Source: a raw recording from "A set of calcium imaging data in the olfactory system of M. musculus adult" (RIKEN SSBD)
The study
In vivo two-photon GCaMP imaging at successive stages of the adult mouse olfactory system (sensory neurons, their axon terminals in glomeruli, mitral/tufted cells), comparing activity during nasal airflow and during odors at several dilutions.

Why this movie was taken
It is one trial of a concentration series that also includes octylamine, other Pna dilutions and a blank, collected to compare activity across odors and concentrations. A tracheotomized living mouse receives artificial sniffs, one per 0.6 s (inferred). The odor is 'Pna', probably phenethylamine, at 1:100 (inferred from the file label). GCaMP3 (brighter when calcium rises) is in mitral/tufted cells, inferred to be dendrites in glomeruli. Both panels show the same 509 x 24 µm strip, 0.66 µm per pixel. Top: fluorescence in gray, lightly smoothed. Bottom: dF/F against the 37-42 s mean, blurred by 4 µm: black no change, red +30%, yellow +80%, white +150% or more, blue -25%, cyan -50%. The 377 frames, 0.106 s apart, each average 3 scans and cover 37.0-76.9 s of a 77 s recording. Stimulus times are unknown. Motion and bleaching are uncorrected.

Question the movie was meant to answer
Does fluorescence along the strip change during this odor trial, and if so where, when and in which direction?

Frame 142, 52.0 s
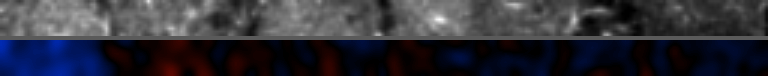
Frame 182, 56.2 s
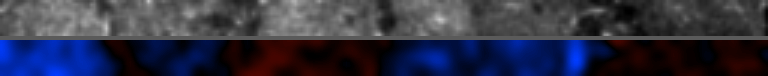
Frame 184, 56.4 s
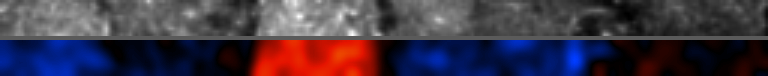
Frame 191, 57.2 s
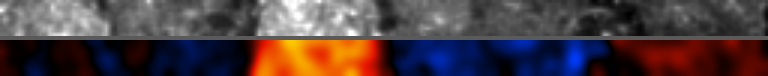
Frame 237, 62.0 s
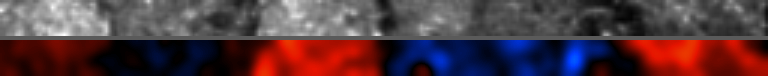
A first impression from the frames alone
Suppression is complete before the neighbouring glomerulus surges. By 56.2 s this stretch is already about 8% below average and its thin process about 19% below, the levels they then hold for some six seconds. The middle glomerulus is then only about 4% up after a first weak rise of 9%, and its surge comes at 56.3-56.4 s. The suppression also does not deepen visibly as the surge grows to 60-70%. GCaMP3 decays slowly, so the loss of drive probably began even earlier. This order argues against inhibition scaled to the output of the middle glomerulus. Reduced sensory input, presynaptic inhibition, or inhibition from glomeruli outside the strip fit better. The earlier notes left this timing argument undrawn. A small dip in the no-odor trial means a change in the air stream could contribute.

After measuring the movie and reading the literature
Suppressed stretch misses one sniff, then stays silent
In this one odor trial, a strip of olfactory bulb output misses a sniff and sinks in half a second to the level it has when the sniff rhythm stops, so it looks suppressed before its neighbour surges, although both change on the same sniff.

Before the odor, the suppressed stretch answers every artificial sniff, rising and falling each 0.6 s by 5.6%. Near 70.4 s the rhythm stops in all five movies, probably because the airflow stops (inferred), and the stretch sits near -14%.

The observation is correct. At 56.19 s the stretch is at -17% and its process at -40%, near the levels they then hold, while the middle glomerulus is at +7% and surges over the next three frames. The order holds across windows and row ranges.

The inference from it is weak in this movie. The sniff peak at 55.34 s is normal, and the stretch leaves its template only when the next response is due, at 55.87 s; the middle leaves its own at 55.76 s. On that sniff the stretch is 6 SD low and the middle 12 SD high, whatever decay constant from 0.2 to 0.6 s is assumed. One missed response, with decay of 0.2-0.45 s, takes the stretch to its rhythm-free level, which the plateau matches within a point. Little is left to remove, so it cannot deepen as the neighbour grows.

The same-sniff start is seen in one of three Pna trials. At 1:2700 and 1:8100 the stretch fails a sniff before the middle clearly responds, as the reader proposed. But the left glomerulus fails on that sniff too, and the stretch also falls in the blank, so a disturbed sniff is likely. At 1:100 the left glomerulus recovers on the next sniff and the stretch does not, when the middle is already surging. Loss specific to the stretch is therefore not seen before the surge.

The reader's conclusion, that suppression does not scale with the middle glomerulus, rests better on other trials. The middle responds by 88, 84 and 80% at the three Pna doses, but the stretch is silenced only at 1:100; at the others it keeps 0.54-0.64 of its signal, much like the blank (0.65). Octylamine silences it without a middle response, gradually and after one recovered sniff. Two of four odor trials thus reach the rhythm-free level. Equal calcium need not mean equal output.

The cause is untested: reduced sensory drive, or inhibition from elsewhere. The nearest opened paper, PMC8059884, already reports mitral/tufted suppression matched by reduced glutamate input. The likely source paper was unavailable. Each condition is one trial, dose follows trial order, and airflow was not recorded.

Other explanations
1. Inhibition driven by the middle glomerulus. For: in this trial it rises on the same sniff, one frame earlier at 3 SD; process depth correlates -0.40 with it. Against: similar middle responses with full or partial suppression; octylamine silences the stretch without it; the stretch fails a sniff earlier at 1:2700 and 1:8100, though that sniff is confounded. About 10%.

2. Airflow change only. For: the blank stretch falls on the first sniff (-3.2 SD) and keeps 0.65 of its above-floor signal, matching 0.64 and 0.54 at 1:2700 and 1:8100, so those partial dips are not shown to be odor-specific. Against: in the blank the left glomerulus rises on that sniff (+3.2 SD); the blank stretch keeps its rhythm (5.7 against 6.7%); at 1:100 the left keeps its rhythm (6.9%) while the stretch has none. About 8% for the whole lasting effect; likely for much of the first missed sniff.

3. Inhibition from the dim end or glomeruli outside the strip. For: octylamine drives the dim end from 55.66 s, and the stretch silences gradually, recovering for one sniff (-0.7 SD at 56.54 s) and reaching its plateau near 58 s. Against the dim end in Pna: similar 25-34% rises at all doses. Outside glomeruli untestable. About 30%.

4. Motion, focus or bleaching. Shift at most about 1 pixel here, but up to 3 in octylamine's right half, where the fit is poor. The rhythm-free floor itself differs between trials (stretch -14 to -28%). Fast onset and partial recovery argue against. About 2%.

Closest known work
Nearest opened: PMC8059884 (passages read). Same: odor suppression of mitral/tufted calcium over repeated sniffs, nearly always with glutamate suppression, which points to reduced input. Differs: glutamate measured; no comparison with a rhythm-free floor in the passages read. Left as new: only that comparison, and one trial silenced at the strongest dose beside two that were not.

PMC11908152 (passages read). Same: dose-dependent suppression of mitral/tufted glomeruli; cites Economo 2016 as finding that the amount of excitation poorly predicts the amount of suppression. Differs: many glomeruli, awake mice; supports interglomerular inhibition.

PMC6597857 (passages read). Same: artificial inhalation, inhalation-linked suppression; detection depends on baseline activity. Differs: slow inhalation, few clean-air responses.

PMC13116878 (passages read). Same: basal glomerular activity falls when nasal airflow is blocked; cites Iwata 2017 for airflow-driven mitral dendrites in about 80% of glomeruli. Differs: no odor suppression of the rhythm in the passages read.

PMC7335155 (passages read). Antagonism in sensory neurons; odor mixtures, not odor against airflow.

Not available: Economo 2016 (PMC6474342, tried); Inagaki 2020, 'Widespread inhibition, antagonism, and synergy in mouse olfactory sensory neurons in vivo', title seen only.

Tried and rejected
- Timing in this movie as evidence against the middle glomerulus: rejected; same sniff. The lead does exist at 1:2700 and 1:8100 but is shared by the left glomerulus.
- Lack of deepening as evidence: rejected for the stretch; plateau equals the rhythm-free level.
- 'Drive was lost even earlier': rejected; the 55.34 s peak is normal and the stretch follows its template until 55.76 s.
- Same-sniff onset as a general rule: rejected by my own check; 1 of 3 Pna trials by per-sniff drive. Automatic onsets say 1:8100 is also near-simultaneous (55.44 and 55.55 s), but that middle onset moves to 55.97 s at 4 SD, so it is not counted.
- Floor plateau as a general rule: rejected; at 1:2700 and 1:8100 the stretch stays 12 points above it.
- Decay assumption: signs and ranking in this trial unchanged for 0.2-0.6 s.
- Processing: 3-scan averaging (0.106 s) cannot resolve a one-frame lead. It cannot create the four-frame order. The 4 µm blur cannot mix regions about 70 µm apart, and these traces use the lightly smoothed gray panel. The detector offset affects percentages, not order. The excerpt starts at 37 s and the narrow strip leaves out other glomeruli, so a source outside it would be missed.
- Onset detector limits: drift gives 17 false hits for the left glomerulus in the main movie; process at 1:2700 never crosses threshold.

